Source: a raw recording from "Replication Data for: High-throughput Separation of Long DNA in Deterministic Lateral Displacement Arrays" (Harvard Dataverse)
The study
The authors drive stained, purified DNA of different lengths and concentrations by pressure through PDMS micropillar arrays, in which large particles can be pushed sideways by the pillars while small ones follow the flow. They record where the DNA runs across the array at inlet and outlet. There are no cells; motion is passive.

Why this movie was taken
It is one of a series on phage T4 DNA (166 kbp) at two concentrations and several pressures. Here the sample is 23 µg/mL (above the overlap concentration) in 0.26x TE, with water as running buffer, at 2000 mbar (about 17 mm/s in the gaps). Sample enters along one side, beside DNA-free buffer; which side in the frame is not stated. Outlet region; flow is inferred to run bottom to top. Grey is widefield YOYO fluorescence of DNA; pillars (pitch about 18 µm, gaps 2.8 µm, row shift 1/50) are unstained. 10x, 1.6 µm/pixel. Excerpt of 220 consecutive frames, 101.7 ms apart, from 3.76 to 26.05 s of a 30 s recording. With 100 ms exposures, fluid crosses more than the whole field per frame: single molecules are blurred and apparent pattern motion may be aliased. Flow start is unknown; contrast is fixed (gamma 0.7), with slight smoothing.

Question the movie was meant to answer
Where across the array width does the DNA run near the outlet at this concentration and pressure, and does that position or its brightness change over time?

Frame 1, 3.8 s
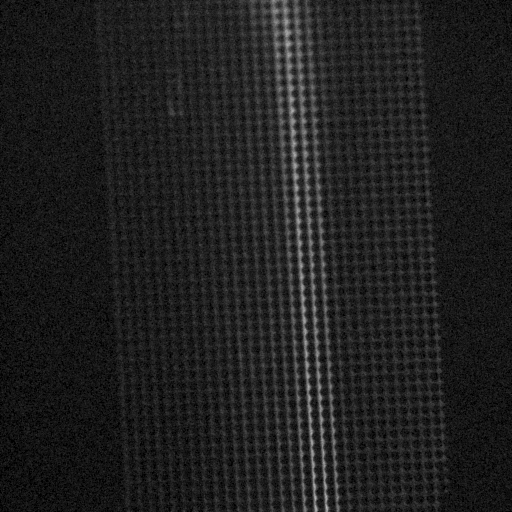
Long phage T4 DNA molecules, stained with YOYO, are being carried by pressure-driven flow through a forest of PDMS pillars. In free solution, each 166 kbp molecule is a soft random coil roughly micrometres across, comparable to the 2.8 µm gaps. At this concentration the coils overlap, and the fast flow should also stretch them. In deterministic lateral displacement, objects above a critical size are bumped sideways by one-fiftieth of a pitch per row, while smaller ones zigzag with the fluid. A coil has no fixed size, so deformation and interactions with its neighbours could change which path it takes. The recording asks where the DNA travels near the outlet and whether that path holds.

DNA is already arriving in this first frame. Most of it runs in three or four neighbouring lanes somewhat beyond mid-width, closer to the right-hand wall, and the band stays in nearly the same place along the visible array. Weaker signal flanks it, mainly on the left. The faint lattice elsewhere may be sparse DNA or background light. Such a narrow band suggests little spreading, but without the inlet position it does not distinguish bumping from zigzag. A faint patch in the left lanes could be a passing or trapped DNA clump. Each exposure blurs moving molecules into streaks, so the bright lanes report time-averaged DNA flux.

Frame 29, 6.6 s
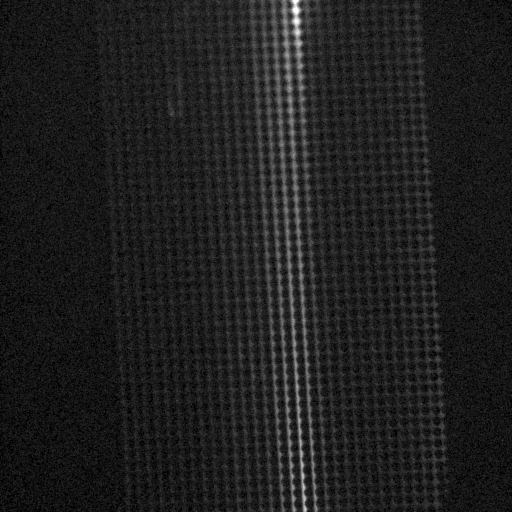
The DNA stream is unsteady: it wanders across lanes and delivers DNA in uneven amounts. Its brightest part moves two to three lanes rightward by 5.0–5.5 s, spreads over five or six lanes around 5.7–6.1 s, then by 6.6 s lies about two lanes left of where it started over most of the visible length. Upstream and downstream lanes shift together to within an exposure or so, which suggests that the stream is redirected upstream rather than moved by sorting in this window.

DNA also crowds at the downstream end. From 4.4 s a dense packet fills two lanes and the spaces between rows there; it lasts about half a second, its upstream tail retreating outletward at roughly 0.6 mm/s, and has gone by 5.0 s. A smaller packet forms at 6.4 s and has almost left by 6.6 s. In fluid moving at 17 mm/s neither can be DNA simply passing through, so molecules are probably being held up there. Overlapping, stretched coils may store elastic stress and make the flow unstable, as reported for concentrated DNA in other pillar arrays [PMC10893274], though inlet fluctuations or clumps could also contribute. The faint left patch has not moved, so it is trapped or fixed, not passing.

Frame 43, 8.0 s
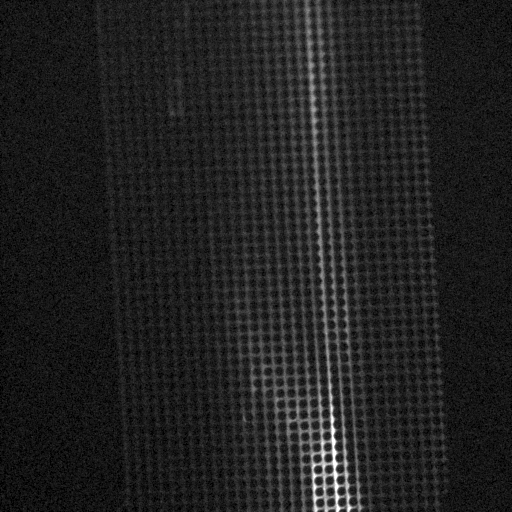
The DNA has built a dense, organised region inside the visible array, which suggests collective behaviour of overlapping coils rather than just a wandering stream. The stream first dims, weakest around 7.1–7.3 s, while shifting right by roughly one to three lanes. A faint patch then appears at the upstream end, left of the stream, at 7.5 s. By 8.0 s it is a bright wedge with a slanted left edge.

That edge advances about 0.1 mm between 7.8 and 8.0 s, far slower than the fluid, though aliasing could distort its speed. If real, it is a concentration front through which molecules pass, or DNA held back. Inside it, DNA fills the spaces between successive rows as well as the flow lanes, outlining pillars. It is probably entering slow zones through sideways flow or recirculation driven by elastic stress; a partial clog could look similar.

The earlier view that only upstream redirection matters now looks too simple: DNA also reorganises here.

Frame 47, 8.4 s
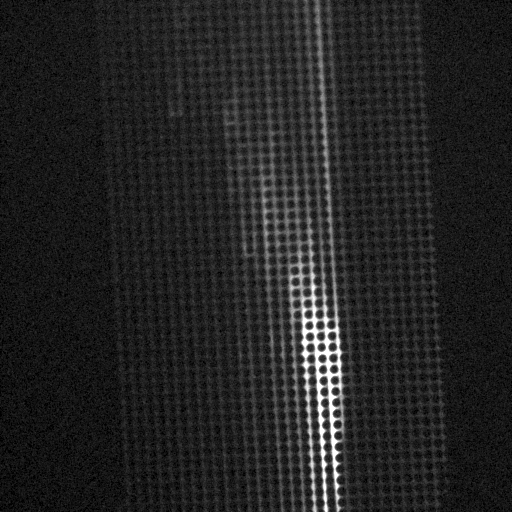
The dense DNA region travels downstream as a coherent body, like a concentration wave rather than a fixed clog. From 8.0 to 8.4 s its brightest front advances about 0.3 mm, roughly 0.7 mm/s, keeping its stepped, slanted left edge. It changes gradually between exposures and keeps row-scale edges, which a structure moving with the 17 mm/s fluid could not, so the slow motion is probably real and aliasing less likely.

Within this body, bright DNA fills the spaces between rows as well as the lanes, sparing only the pillars. Behind it, by 8.3–8.4 s, the strongest signal returns to two or three lanes, so the between-row spaces fill as the wave arrives and empty after it passes. In arrays of triangular pillars, DNA waves come with an abrupt accumulation of DNA in vortices between successive pillars [PMC10603618]; stretched, overlapping coils may collect in such slow zones here too. A loosely bound, creeping aggregate is also possible. Downstream, the stream thins to mainly one lane, so DNA may be temporarily withheld.

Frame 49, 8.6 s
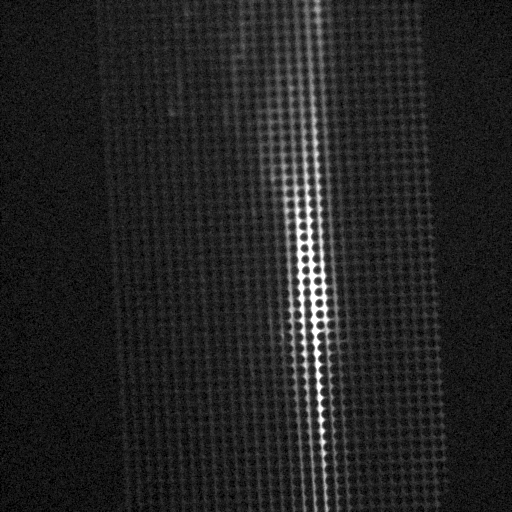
The dense DNA wave keeps travelling downstream and narrows as it passes. Its brightest front advances about 0.2 mm in 0.2 s, roughly 0.8 mm/s, matching the earlier pace, so a slow concentration wave remains more convincing than an aliased pattern. DNA densely surrounds about three neighbouring pillar columns until 8.5 s, but only one or two by 8.6 s. Its path also shifts about one lane left.

Behind the wave, the between-row spaces have emptied and the upstream stream has dimmed to a few lanes with little DNA flux. This makes a permanent clog unlikely: DNA accumulates outside the fast lanes, then clears within a few exposures. Relaxing, recoiling molecules could do this, but so could a pulse of richer sample passing through.

Ahead of it, DNA recovers from essentially one lane to several, consistent with release of material held back, though leftward redirection could contribute. The small far-left patch stays at the same pillars, so it is probably DNA trapped there.

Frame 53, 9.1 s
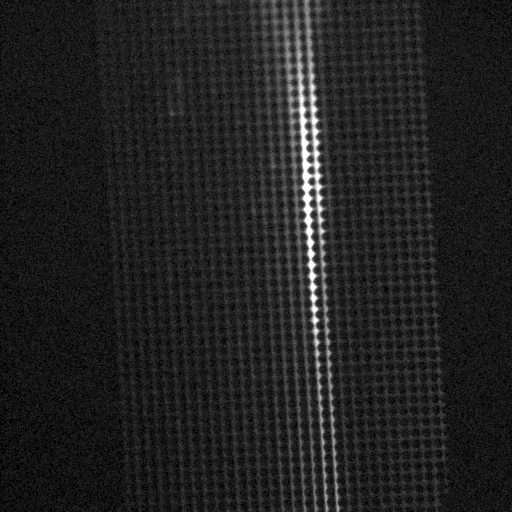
The DNA wave is losing its crowded body as it moves downstream, drawing out into a narrow stream. DNA fills the between-row spaces around two pillar columns until 8.8 s, around roughly one by 9.0 s, and by 9.1 s it is mostly confined to two adjoining lanes, with little sideways bridging left. The wave's tail advances about 0.2 mm in 0.4 s, roughly 0.5 mm/s, somewhat slower than the front earlier. The body therefore still creeps while the fluid races through.

Ahead of it, a smaller packet separates in the left lanes at 8.7 s and reaches the downstream edge by 8.8 s, leaving a dim stretch between. The wave can evidently shed DNA in pulses, though a separate pulse is possible. Probably the crowding falls too low for coils to keep holding each other between rows, so they drain into the lanes; a shrinking supply fits equally well. Behind the tail, flux is modest and the path lies about one lane further right, so the stream is still wandering.

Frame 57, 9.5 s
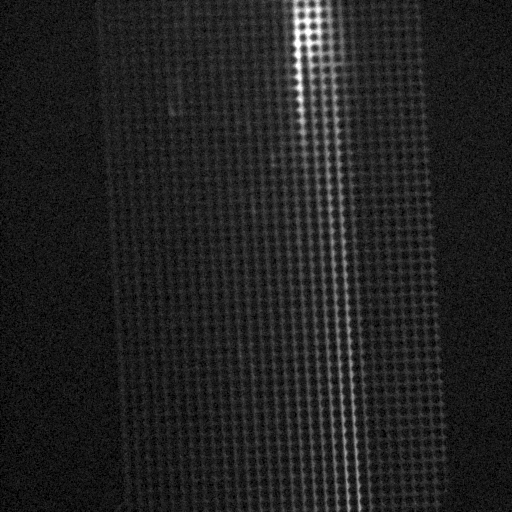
The DNA wave moves on toward the outlet and, instead of simply draining into lanes as I suggested at 9.1 s, it crowds again. The tail of its bright lanes advances about 0.4 mm in 0.4 s, roughly 0.9 mm/s, faster than it moved before and close to the earlier front speed. By 9.3 s only two main lanes carry the wave's DNA; by 9.4–9.5 s DNA bridges the spaces between rows again near the downstream end, densely around two pillar columns and more faintly to their right.

Meanwhile the upstream stream dims and shifts about two lanes right, yet the wave's tail stays in its old left lane. Fluid crosses the field within one exposure, so the tail does not simply mirror the present supply, which favours slow, retained DNA over a rich pulse riding with the flow. The redirected stream now runs beside the wave, so its molecules are probably being drawn into the crowded zone, perhaps by elastic stress pushing flow sideways; a loosely bound aggregate spreading across lanes remains possible.

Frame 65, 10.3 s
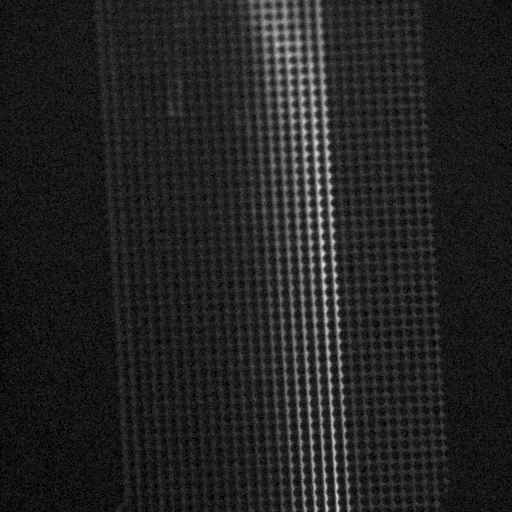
The first DNA wave leaves the visible array, and crowding starts again near the outlet. The wave's tail clears the downstream edge by 9.8 s, consistent with its slow pace, leaving mainly two bright lanes. At 9.9–10.0 s DNA again fills spaces between rows around those lanes, but only near the downstream end, and this dense patch is gone by 10.2 s. No slow body was seen travelling up to it, so it probably gathered there, as the packet at 4.7 s also seemed to, perhaps as stretched, overlapping coils hindered one another; a fast-arriving clump remains possible.

From 10.2 s the DNA stream widens leftward to about five or six lanes and brightens along the whole field, pointing to a redirected and richer supply from upstream. By 10.3 s DNA also bridges rows in a broader, less dense downstream patch, strongest toward the left lanes, suggesting additional sideways spreading here. The far-left trapped patch persists throughout.

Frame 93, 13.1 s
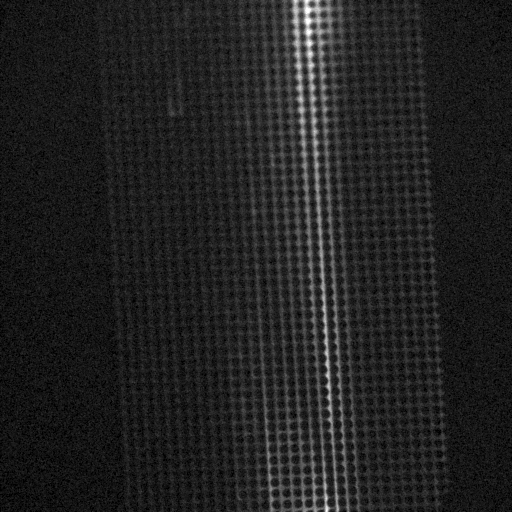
DNA now crowds near the outlet in repeated bursts, at least one of them creeping in from mid-field, and a new dense region is entering from upstream. The downstream patch becomes dense and bridges several columns at 10.4–10.6 s, and is gone by 10.8 s. At 11.0 s the stream brightens along the whole visible length. A bright stretch in two or three lanes then moves from 0.3–0.5 mm short of the downstream edge to that edge by 11.5 s, about 0.7 mm/s, bridging rows as it goes. That is the first wave's pace, so slowed DNA can also gather inside the array and travel. By 11.7 s DNA spreads over about five lanes; another burst crowds the outlet end at 11.9–12.1 s and leaves one or two lanes by 12.2 s.

Crowding returns at 12.6 s, and at 13.1 s it bridges rows rightward there. Around 13.0 s DNA also outlines pillars across about five columns left of the stream at the upstream end, with an edge like that of the first wave at 7.5–8.0 s, probably a second wave, fainter so far. Bursts every 0.4–0.8 s favour a repeating elastic instability over one stray aggregate, although the surge at 11.0 s shows that uneven supply also feeds them.

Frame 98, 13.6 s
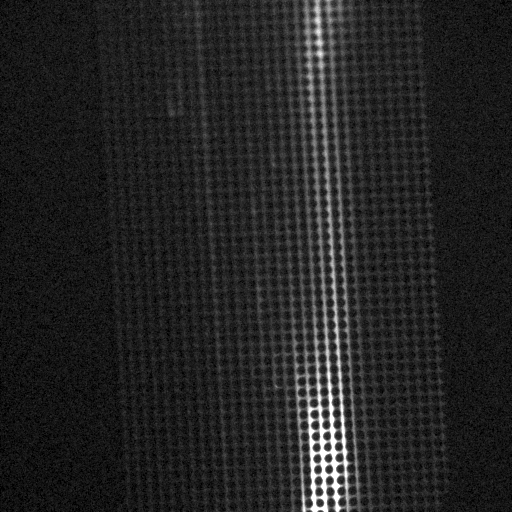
A second DNA wave has now formed and repeats the first wave's build-up, which strengthens the case for a recurring collective process. The stream dims at 13.2–13.3 s as DNA begins filling the between-row spaces at the upstream end. By 13.4 s a dense, stepped wedge encloses several pillar columns. Its front then advances about 0.1 mm in 0.3 s, slower than the first wave in mid-array but close to that wave's pace on entry. The broad patch at 13.1 s was probably only a precursor, since it mostly fades before this body builds further right.

Fainter crowded islands trail off the wedge's left flank at 13.3–13.4 s, then dissolve into thin lanes by 13.5–13.6 s, while the body narrows to two or three columns. Crowding probably persists only where overlapping coils are dense enough to hinder one another. Meanwhile, DNA gathers again near the outlet at 13.5–13.6 s, far ahead of the wave, supporting local crowding there. Pulsed supply remains possible.

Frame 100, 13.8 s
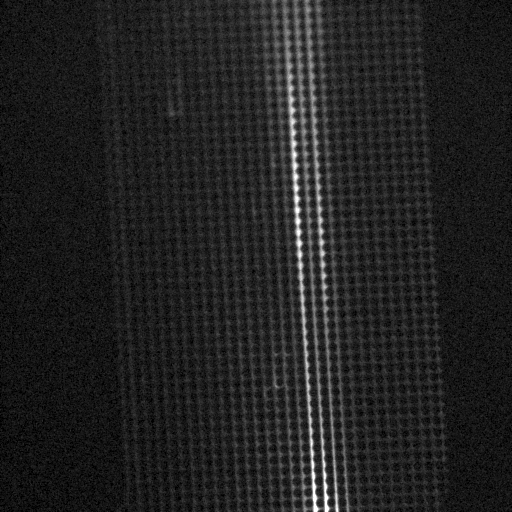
The second dense DNA body empties into the flow lanes instead of creeping onward as a crowded wave, so I was premature at 13.6 s to call it a repeat of the first. By 13.7 s DNA bridges the rows around hardly more than one pillar column near the upstream end, and by 13.8 s only a few lanes remain there. Its DNA has meanwhile run ahead: the leading end of the bright lanes advances about 0.4 mm in 0.2 s, so by 13.8 s the brightest stretch lies in one or two lanes of the outlet half. At roughly 2 mm/s that is faster than the first body but still far below the fluid speed, unless several arrivals blend. Probably the overlapping coils fell below the density needed to hinder one another and drained into the fast lanes; a loosened clump could do the same.

By 13.8 s the stream has also shifted about two lanes left along the visible length, again suggesting upstream redirection, and the crowding near the outlet has gone.

Left of the collapsed body, faint hooks span about three rows and stay put despite the flow. They are probably DNA strands snagged on pillars: at roughly 55 µm, the clearest is comparable to one fully stretched T4 molecule, though it could be a bundle.

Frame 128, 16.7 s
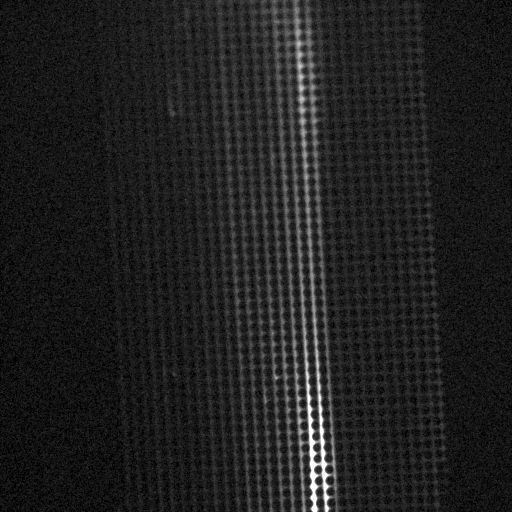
The DNA released from the second body crowds at the outlet, and after a lull crowding starts again at the upstream end. At 13.9 s a dense stretch occupies the outlet third; by 14.0–14.1 s it bridges several columns at the outlet edge, while the upstream end briefly crowds two lanes again. The stream then narrows to mainly one lane, staying brightest toward the outlet although the fluid crosses the field in one exposure, so DNA is probably slowed there; crowding returns at 14.9–15.2 s. It then dims, weakest around 16.1 s. The thin signal away from the stream also falls from about 14.3 to 15.7 s, while the trapped far-left DNA stays equally bright, so sparse DNA or dye is scarcer rather than the light weaker.

By 16.2 s two patches outline pillars upstream. By 16.7 s the left patch is gone, DNA densely fills two lanes upstream without advancing much, and the stream has widened leftward to about eight or nine lanes. Dimming also preceded the bodies at 8.0 and 13.4 s, which fits an irregular instability or an erratic supply.

The far-left patch now reads as a U, bent on the inlet side with arms trailing outletward, as snagged DNA would lie, supporting the inferred flow direction. The hook near the stream changed at about 16.1 s into a dot one row further downstream, so its strand probably slipped.

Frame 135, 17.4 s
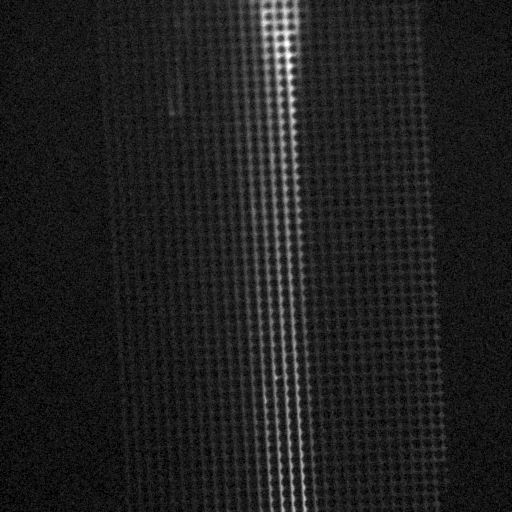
The third upstream DNA body collapses rather than becoming a slow wave. DNA bridges two lanes at 16.7 s, but is mostly confined to one bright lane by 16.8 s. That same exposure shows dense crowding across several lanes at the outlet end. The body could not have crept there at the first wave's pace, but DNA released into fast flow could have, so the collapse probably fed crowding downstream; an independent clump is possible.

The outlet patch shrinks to essentially one lane by 17.0 s, while the lane dims first upstream and stays bright toward the outlet, as expected if DNA drains slowly there. By 17.4 s the stream shares its DNA among about four lanes, centred roughly a lane left, and crowding rebuilds at the outlet around several pillar columns. It recurs without a visible travelling body, supporting local retention of overlapping coils.

The snagged U now shows two arms of roughly 60 µm or more, together too long for one T4 molecule, so it is probably several entangled ones.

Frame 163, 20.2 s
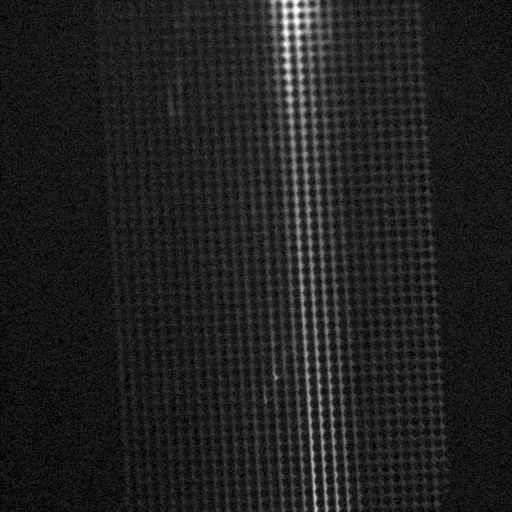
The outlet-end crowding now builds and empties almost rhythmically, with no slow body seen climbing to feed it, which strengthens the case for local retention of overlapping DNA coils. The patch from 17.4 s has gone by 17.9 s, when one lane carries most of the DNA. Crowding restarts weakly at 18.2–18.3 s, bridges several columns at 18.8–19.0 s, drains, returns at 19.4–19.7 s, drains again by 19.8 s and is back by 20.1 s, so bursts come about every 0.7 s. The stream further upstream shows no matching surges, so supply pulses explain these bursts less well, though they could contribute.

From 17.9 s the upstream stream drifts rightward, ending about three lanes right of its 17.4 s position. At 20.2 s it feeds about four lanes, yet the densest outlet DNA sits in the left two, with fainter bridging to their right. The crowded DNA probably lags the redirected supply, as in the first wave.

With the stream gone, the dot shows a tail trailing outletward, so the strand that slipped near 16.1 s is still held, now one row further downstream. A second, fainter snag stays beside it.

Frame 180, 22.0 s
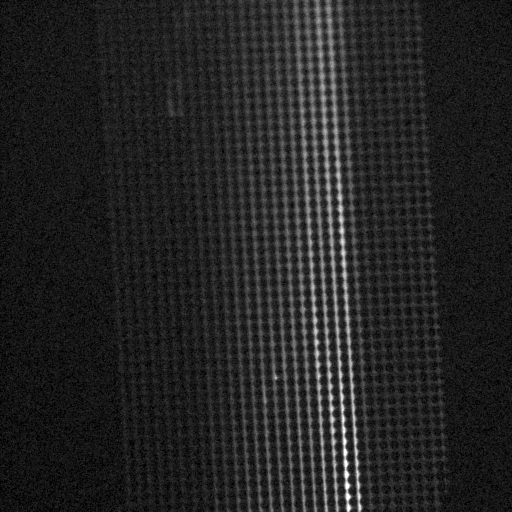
The DNA keeps crowding and draining near the outlet while its upstream supply is redirected and spread. The crowding at 20.2 s has gone by 20.6 s, returns around two columns at 20.9 s, is mostly one lane by 21.1 s, bridges several columns at 21.4 s and has drained by 21.7 s. With no slow body climbing to feed it, this again fits overlapping coils briefly hindering one another, though fast clumps could contribute.

The brightest lanes end about three lanes further right along the whole field. By 22.0 s the DNA occupies roughly ten lanes, with a sharp right edge and a long, fading left flank. Upstream, DNA has probably been shed sideways mainly leftward; a mixture of bumped and zigzagging conformations could also produce this asymmetry.

The brightness gradient has now reversed: two right-hand lanes are brightest and beaded upstream. The outlet end is therefore not the only place DNA accumulates, although a new pulse is possible and no slow wave has formed. The snagged U and dot remain.

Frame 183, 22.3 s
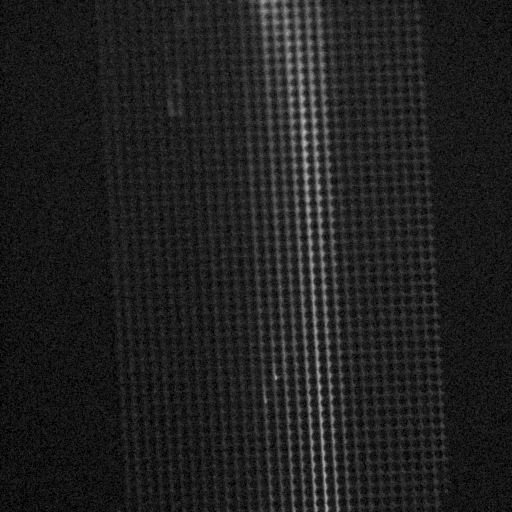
The DNA stream contracts and swings back leftward, so the broad spread at 22.0 s was a passing state. The dense, beaded DNA in the two right lanes upstream has gone by 22.1 s; a body creeping at the first wave's pace would still be near that end, so this was probably a brief pulse or local crowding that drained into the fast flow. The long left flank fades by 22.2 s, leaving about six or seven similar lanes, and by 22.3 s the right edge has also retreated, with the main lanes two to three further left along the whole field, again implying redirection upstream. Such rapid loss of the left flank weakens my suggestion that a stable mixture of bumped and zigzagging conformations made the asymmetry.

At 22.3 s, DNA begins crowding the left lanes at the outlet edge, left of the lanes now fed most strongly from upstream. Local retention or sideways elastic stress could cause this offset, as could a supply change within the exposure. The snags remain.

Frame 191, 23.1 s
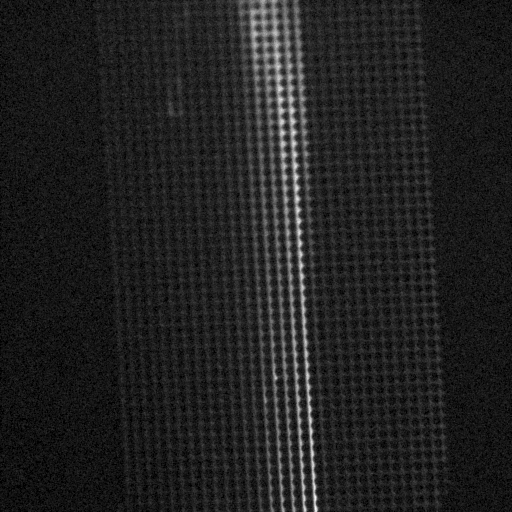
The DNA keeps crowding and clearing near the outlet, now within about 0.3 s, while its supply changes underneath. The crowding of 22.3 s persists in two lanes at 22.4 s as the rest of the stream dims, and is gone by 22.6 s. By 22.7 s DNA again has a sharp right edge and a fading left flank. A dense patch then fills the between-row spaces at the outlet at 22.8 s, bulging right beyond that edge, and has drained by 23.0 s into mainly one right-edge lane.

At 23.1 s crowding returns, but leftward. Upstream, the right-hand lane is brightest; toward the outlet, the densest DNA lies one to three lanes left of it, bridging rows. Sideways spreading in either direction suggests that overlapping coils divert flow locally, probably through elastic stress. The supply alone explains this less well, although it also stepped a lane left since 23.0 s, perhaps during the exposure. The snags persist.

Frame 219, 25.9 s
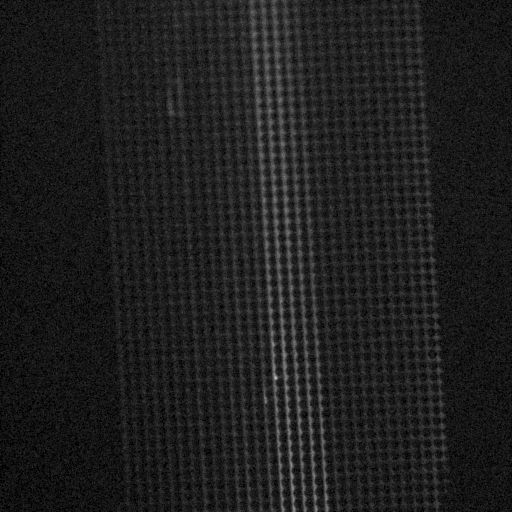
The DNA crowds near the outlet more strongly than at any time since 17 s, then enters a quieter phase as its supply weakens. From 23.2 to 23.5 s DNA densely fills the spaces between rows around several pillar columns, reaching 0.3–0.4 mm back from the downstream edge, just as lanes brighten along almost the whole visible length. A surge in supply therefore probably fed the crowd, which stays after the upstream lanes dim. By 23.6 s it has shrunk to one dense lane with a small patch bridging rows to its right. A smaller patch sits about one lane left at 23.9–24.2 s and has gone by 24.5 s. Crowding returns only modestly around 25.5–25.7 s and is absent at 25.9 s, when DNA is shared thinly among five or six lanes. This fits a need for enough overlapping coils to hinder one another, although a run of incoming clumps could look similar.

The brightest lane moves about three lanes left by 24.5 s, to just left of mid-width, and back by 25.0 s along the whole field. At 24.5 s the fading flank lies on the right, so the leftward shedding I proposed at 22.0 s is not a fixed bias. The DNA's path wanders by several lanes, with no settled position or steady brightness trend. The snagged U and dot remain at their pillars.

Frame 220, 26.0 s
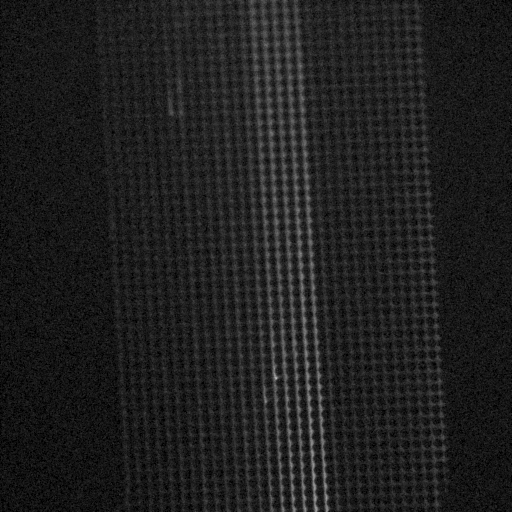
The DNA shifts rightward once more without crowding, while the flow stays in its quiet, weakly supplied phase. At 25.9 s the right-hand lanes carry DNA at the inlet end but fade toward the outlet, where the lanes to their left are strongest. By 26.0 s the rightmost main lane is brightest at the inlet end and mid-array and has nearly matched its neighbours at the outlet, giving about five similar lanes a sharp right edge and a faint left flank. The change crosses the field in about one exposure, as expected for redirected DNA carried by the fast fluid, far quicker than the slow wave. The between-row spaces gain no dense DNA, so redirection alone need not trigger crowding; enough overlapping coils are probably needed too.

The snagged U and dot hold. Over this excerpt, the brightest lane wanders between just left of mid-width and about two-thirds of the way across from the left wall, and its brightness fluctuates in bursts without a steady trend. Elastic interactions among overlapping coils remain a plausible cause, but these frames cannot exclude fluctuating supply or loose aggregates.

